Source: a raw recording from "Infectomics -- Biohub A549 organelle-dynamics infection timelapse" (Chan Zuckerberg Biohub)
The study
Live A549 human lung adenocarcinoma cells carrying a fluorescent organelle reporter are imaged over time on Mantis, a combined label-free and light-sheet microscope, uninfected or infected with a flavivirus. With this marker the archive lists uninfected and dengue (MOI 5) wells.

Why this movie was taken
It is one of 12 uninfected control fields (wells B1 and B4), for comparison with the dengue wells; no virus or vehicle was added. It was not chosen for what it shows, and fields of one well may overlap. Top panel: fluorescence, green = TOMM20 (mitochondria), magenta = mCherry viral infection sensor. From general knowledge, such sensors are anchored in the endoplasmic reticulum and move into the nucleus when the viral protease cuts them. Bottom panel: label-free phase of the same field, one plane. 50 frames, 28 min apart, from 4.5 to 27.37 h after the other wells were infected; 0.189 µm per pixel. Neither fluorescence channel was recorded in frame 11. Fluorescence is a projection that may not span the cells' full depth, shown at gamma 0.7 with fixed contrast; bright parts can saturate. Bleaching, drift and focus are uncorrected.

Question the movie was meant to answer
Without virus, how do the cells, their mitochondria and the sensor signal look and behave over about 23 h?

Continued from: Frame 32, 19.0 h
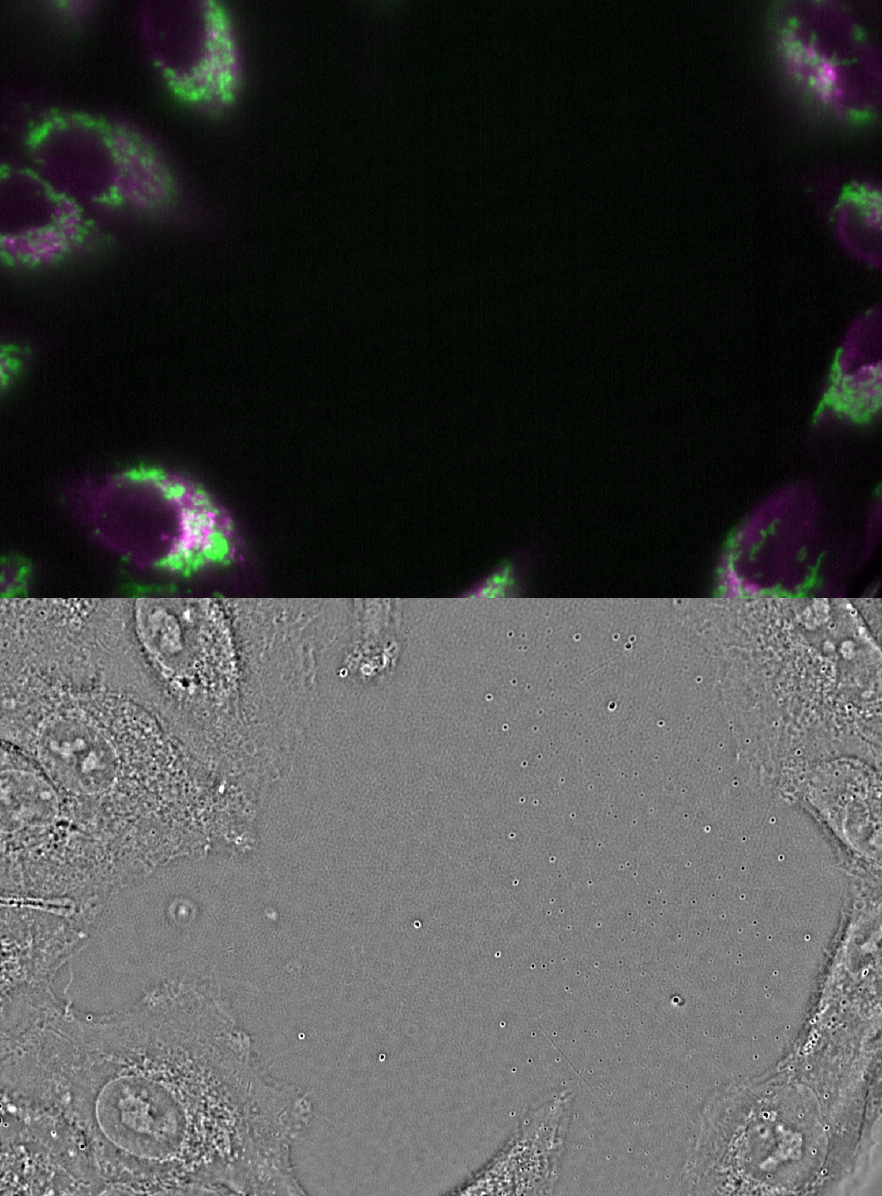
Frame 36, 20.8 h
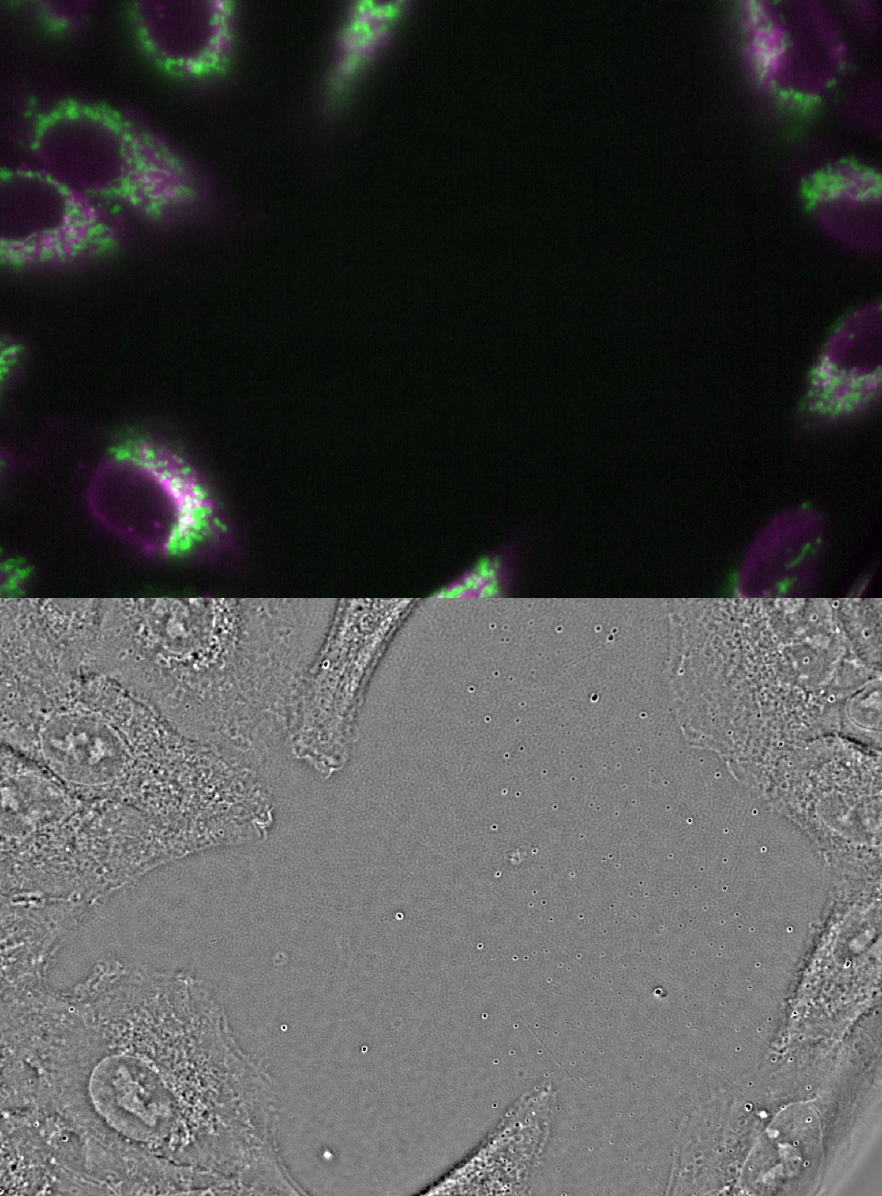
A new cell probably enters the gap from above by sending a narrow process ahead of its organelles. Its ruffling tip advances about 17 µm, mostly before 19.9 h, then slows beside the upper neighbour's lamella; contact between the two may restrain it, but that is a guess. Mitochondria and sensor spots fill the shaft mainly after 19.4 h and still trail the tip by roughly 10 µm. Protrusion therefore comes first here, with organelles following, probably on microtubules. Unlike the earlier folded process, this one persists and thickens.

The left pair holds a shared, tapering front, but their nuclei hardly change place, by perhaps 2–4 µm at most, so this interval gives no evidence on whether the partners travel together or separately. The lower-left cell remains stalled; its mitochondrial clump loosens into a crescent. The presumed daughters at right keep their opposed mitochondrial caps.

The sensor rims the lower-left nucleus, while weak haze persists over the lower-right one, again with no cleavage-like rise.

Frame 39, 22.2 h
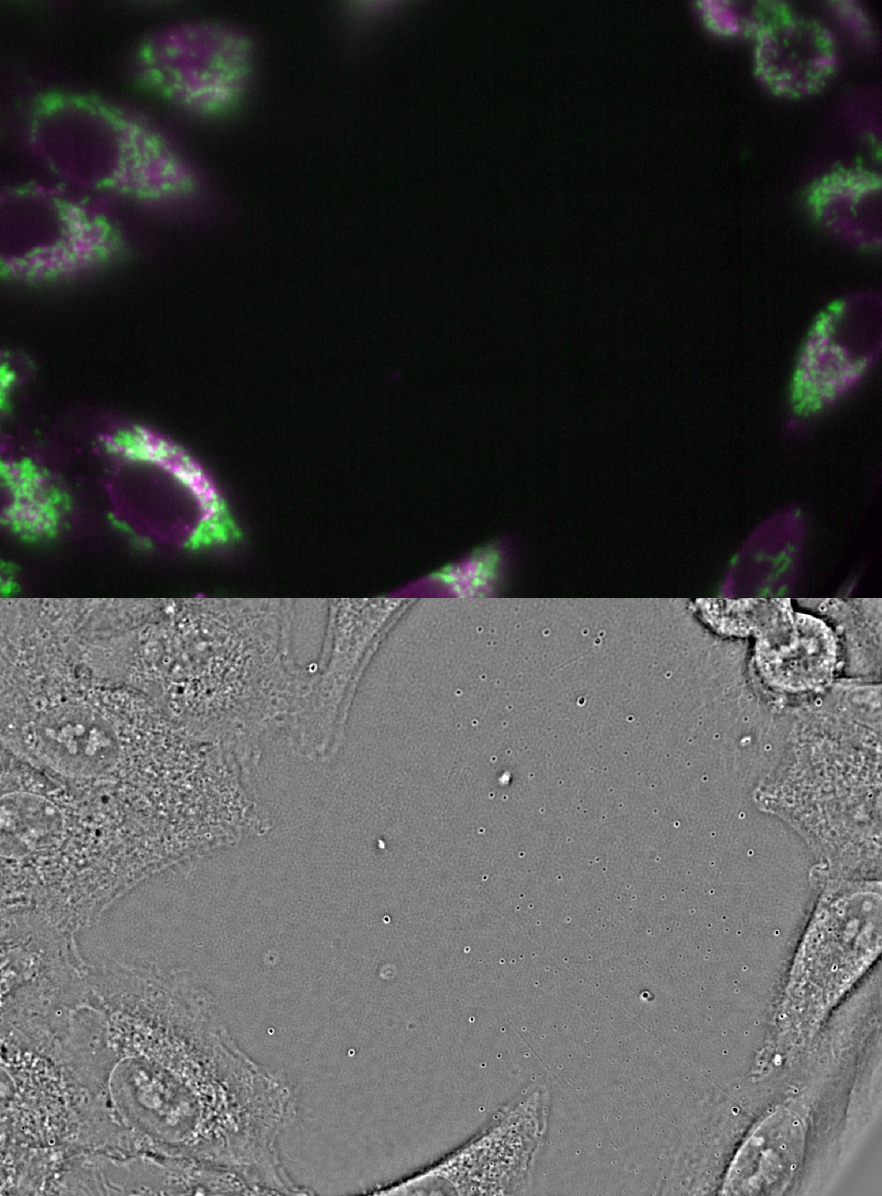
Two cells at the top of the field enter division together. The upper-right cell, still flat at 21.3 h, draws in by 21.8 h, with TOMM20 gathered around its centre and sensor signal filling the middle, then gives way by 22.2 h to two adjoining rounded cells; the partner is cut by the field edge and furrowing was not caught. Rounding may stack membrane over the nuclear region or follow envelope breakdown, so central sensor signal here does not imply cleavage.

The upper neighbour probably divides too. Its nucleus loses its distinct nucleoli by 21.3 h, and at 21.8 h the cell is retracted on fine fibres, with short mitochondria around a bright bar in phase that looks like aligned chromosomes. By 22.2 h a smaller, flattening cell lies there, with no nuclear outline and with sensor across its centre. A sister is not in view, and DNA is unlabelled.

The lower-left cell ends its stall: its nucleus advances about 3–4 µm, mostly by 21.3 h. Its mitochondria stay ahead as an elongated crescent, with one filament beside the nucleus.

The process from above keeps its tip, but most TOMM20 and sensor signal disappears from its shaft, so organelle entry was not lasting; withdrawal or thinning could explain this.

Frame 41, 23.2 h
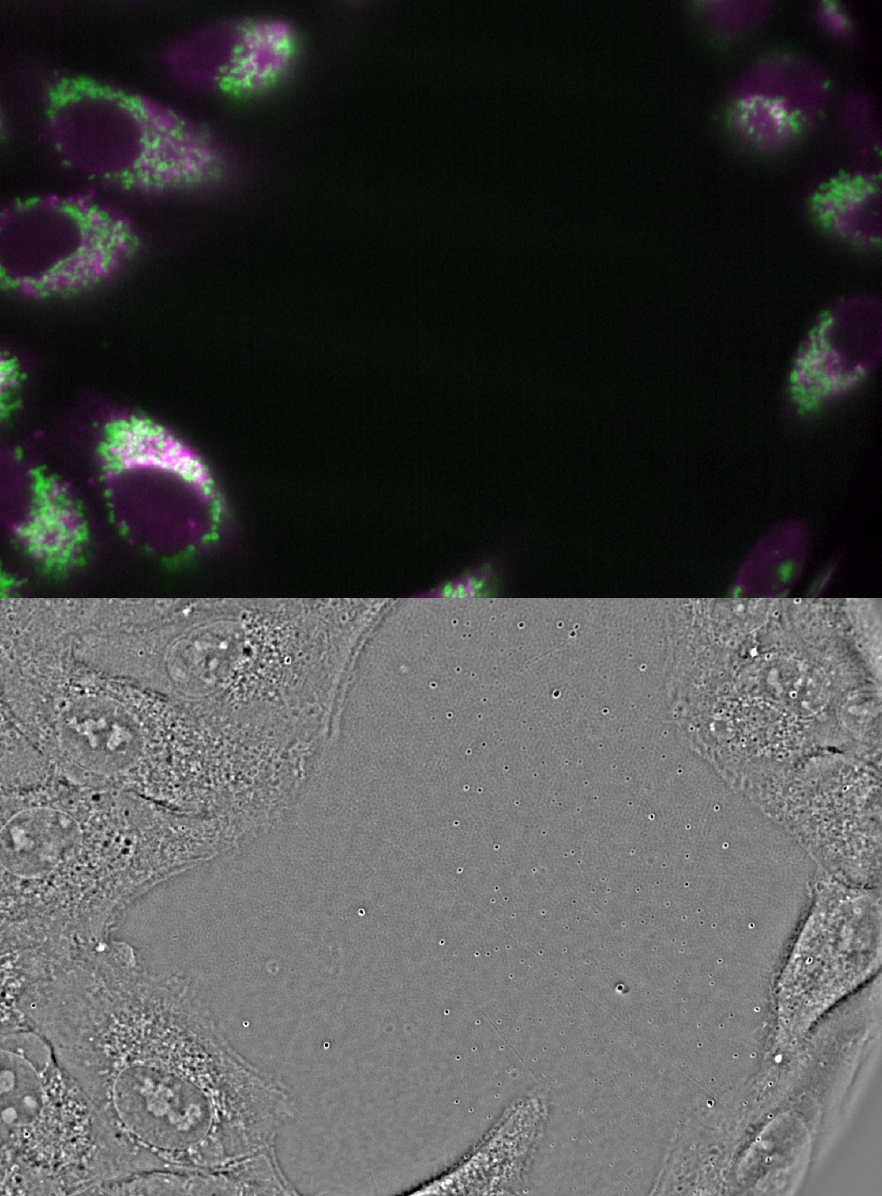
The division at upper right is now well supported: its rounded product re-adheres and flattens within 28 minutes. Filamentous mitochondria extend across its middle at 22.7 h. By 23.2 h phase shows a nucleus with nucleoli, and TOMM20 and sensor are gathered mainly on its gap side. The filaments could reflect re-fusion after mitosis or simply flattening.

The upper neighbour follows a similar sequence, as expected for a cell leaving mitosis. A nuclear outline with internal structure reappears by 22.7 h, nucleoli are distinct by 23.2 h, and its mitochondria clear the nuclear region to form a gap-facing cap. Its nucleus carries diffuse sensor haze, weaker than the cytoplasmic spots, so cleavage need not be invoked.

The left pair's nuclei advance roughly 4–5 µm relative to the cells across the gap and separate by about 4 µm, with a probable boundary now visible between their cytoplasms, favouring two cells. The lower-left nucleus advances less, about 2 µm, while its mitochondrial crescent gathers into a cap at one end and leaves only scattered rods around the nucleus.

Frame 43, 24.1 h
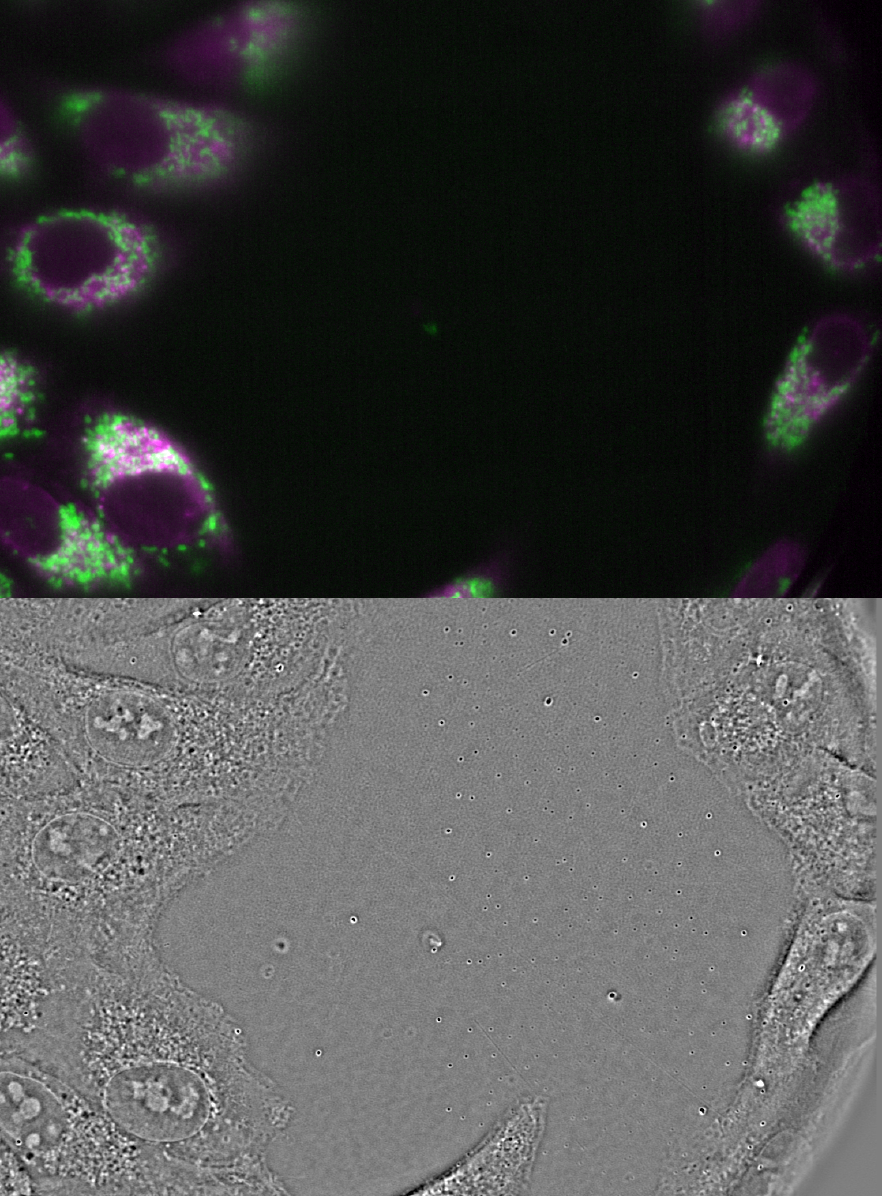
The left-hand sheet keeps moving into the gap, but its cells contribute unequally. Beyond field drift, both nuclei of the left pair advance roughly 6–7 µm with their spacing little changed. The lower partner's nucleus gains on its leading mitochondria, so the mitochondrial mass ahead of it thins; the complete TOMM20 ring is partly explained by its rear entering view. Between it and the lower-left cell, the recessed margin advances steadily by about 8 µm as their lamellae fill the notch. Meanwhile the upper neighbour's smooth edge retracts slightly and turns ruffled.

The lower-left cell slows again, its nucleus moving only about 2 µm while retaining its mitochondrial cap. The cell behind it advances 4–5 µm, carrying its mitochondria up against that nucleus, probably through crowding or slight overlap.

At right, a sharp-edged cell elongates, with mitochondria extending toward its lower tip. Its sensor outlines the nucleus, and nuclear haze elsewhere remains weak, giving no cleavage-like rise. A small TOMM20-channel particle in the gap coincides with newly arrived debris, possibly a cell fragment.

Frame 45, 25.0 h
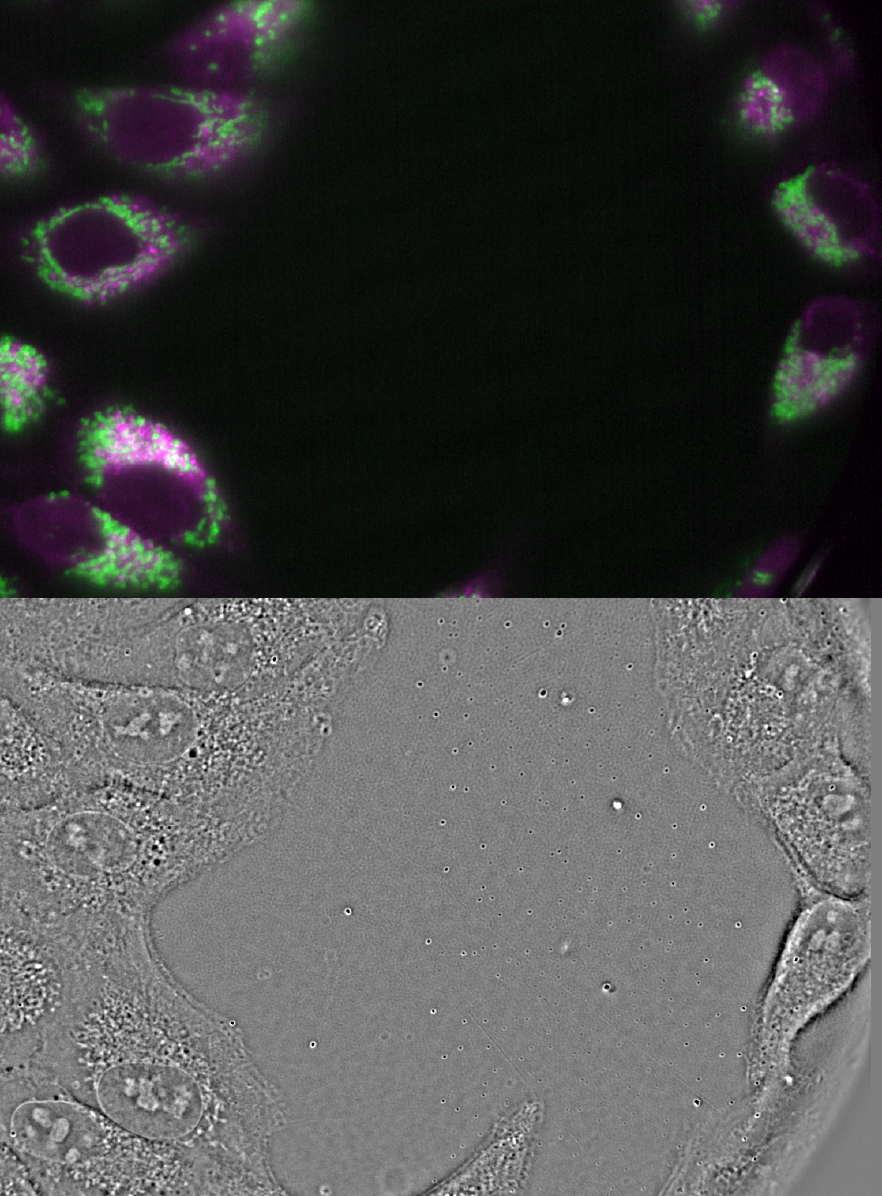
The sheet to the left keeps advancing as separate cells rather than as one front. Both nuclei of the left pair move another 3–4 µm, slower than before, with mitochondria extended around them; the sharper filaments in the upper partner partly reflect better focus. The notch below them stops filling and its margin becomes a smooth, concave arc, probably contractile actin under tension.

The lower-left cell stalls, its nucleus moving about 1 µm, while the cell behind closes by 6–8 µm and wedges its mitochondria alongside that nucleus, supporting crowding.

At right, the sharp-edged cell stops elongating: its body compacts, its lower extension narrows and its mitochondria draw roughly 3 µm back toward the nucleus, probably through contraction. Its upper neighbour spreads its mitochondrial clump into a gap-facing crescent. The bottom cell's tip barely moves, but most of its TOMM20 leaves view.

Nuclear sensor haze remains weak. The TOMM20-channel particle disappears by 24.6 h, so it was probably loose debris.

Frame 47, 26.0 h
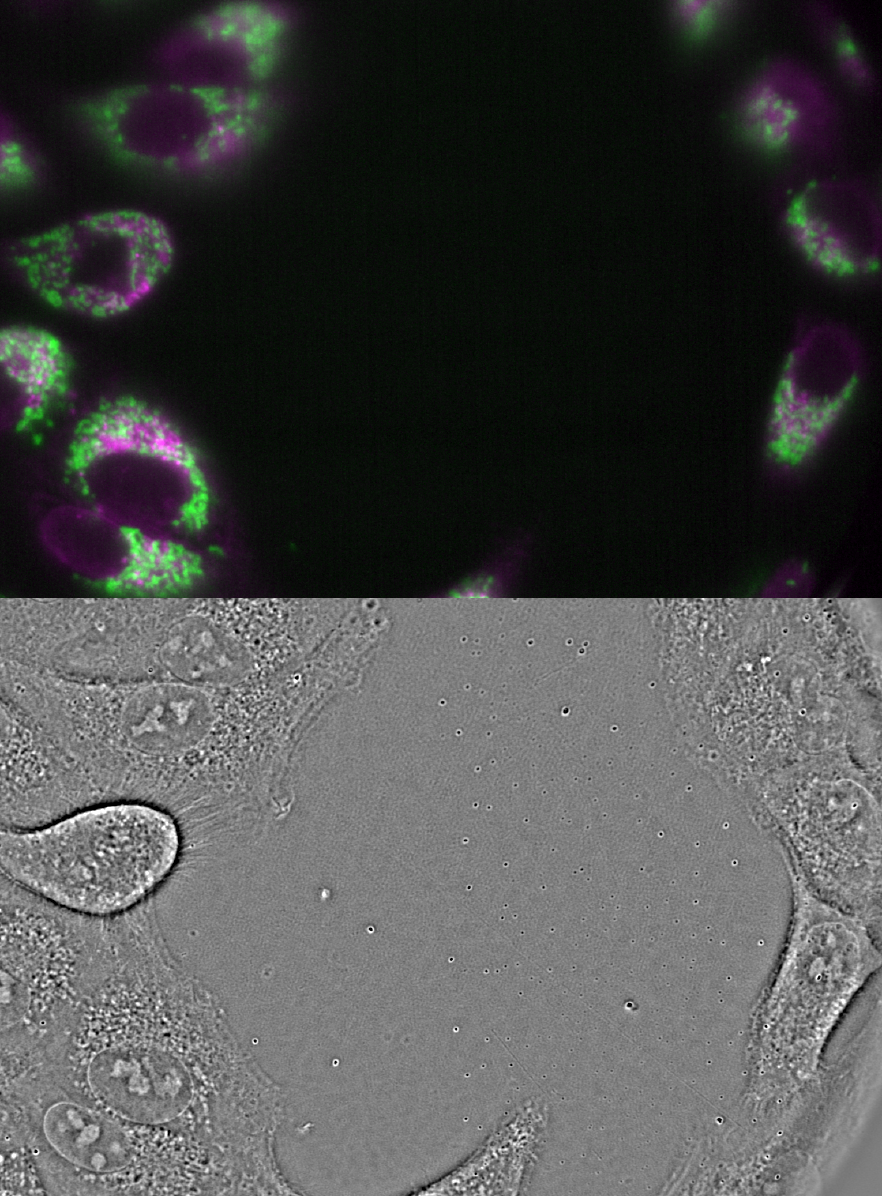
The lower partner of the left pair probably enters mitosis. At 25.5 h it is still flat, with nucleoli and a mitochondrial ring. By 26.0 h it has pulled in its lamella, leaving fine, probably actin-rich retraction fibres, and bulged into a smooth teardrop with no clear nuclear outline in phase. Short mitochondria spread through the body, and the zone they avoid shrinks and turns angular. This suits envelope breakdown around condensed chromosomes, but chromosomes are not labelled, and simple contraction remains possible. The sensor stays cytoplasmic, without cleavage-like central filling.

The upper partner stays flat with intact nucleoli. Such independent behaviour strongly supports two cells, since nuclei sharing cytoplasm usually enter mitosis together.

The lower-left nucleus slips back from the gap by only about 3–4 µm relative to its neighbours, so its stall begins to turn into a slight retreat, while the cell behind keeps closing on it. At right, the compacted cell flattens again and its mitochondria extend back toward its lower end, so its contraction was reversible.

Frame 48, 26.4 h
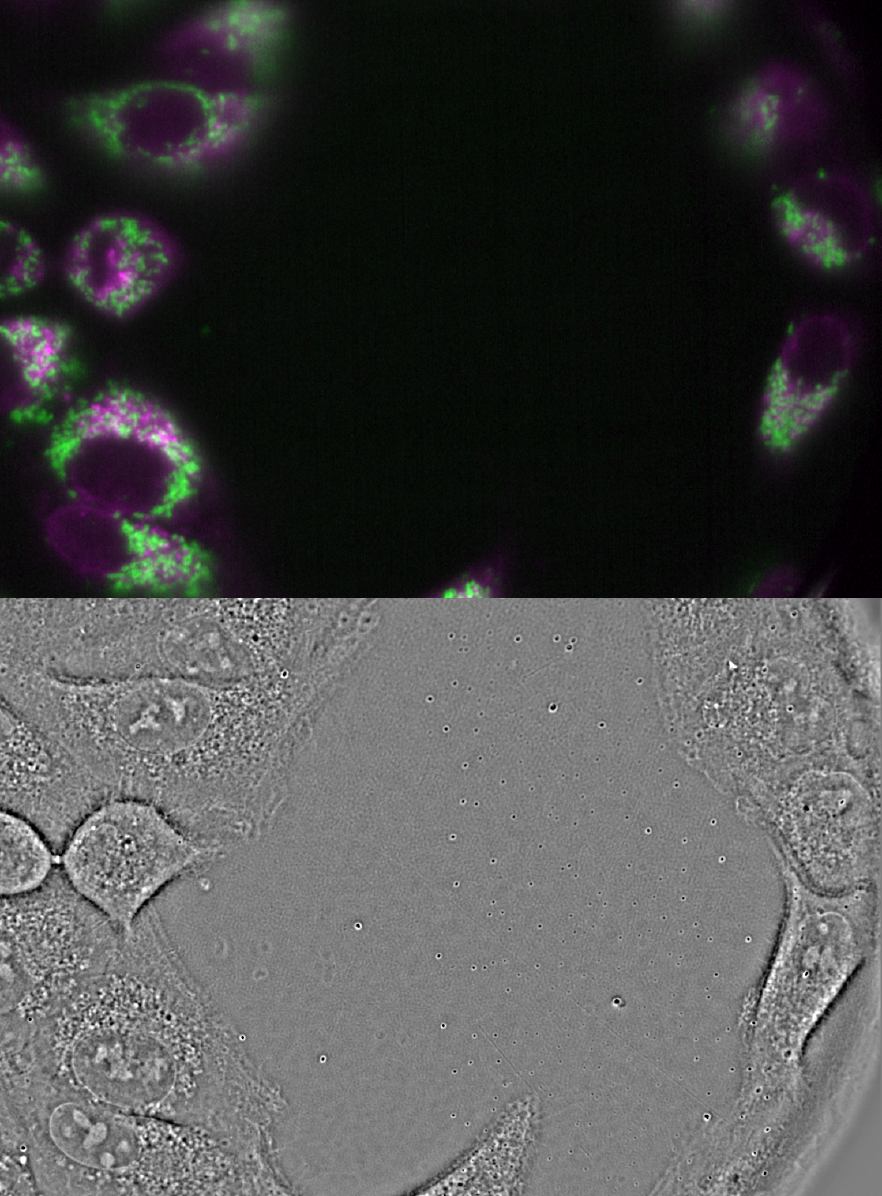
The lower partner of the left pair has divided, which confirms mitosis and rules out the simple contraction I left open. Within 28 minutes its teardrop body gives way to two rounded cells joined by a thin bridge with a bright knot, probably the midbody, so cytokinesis is nearly complete although abscission is not yet evident. Furrowing itself fell between frames.

Both daughters inherit mitochondria, seen as short rods and clumps around the visible cytoplasm. In the complete daughter they avoid a narrow zone on the bridge side, probably the separated chromosomes or a re-forming nucleus, as no nuclear outline is clear in phase. Sensor concentrates just beyond that zone, perhaps where ER membranes gather toward the former spindle pole; the zone itself stays dark, so this is not cleavage-like. The daughter already draws out corners toward the gap and downward, probably re-spreading where retraction fibres kept adhesion.

The upper partner remains in interphase, further supporting two cells. At right, the sharp-edged cell barely moves beyond drift.

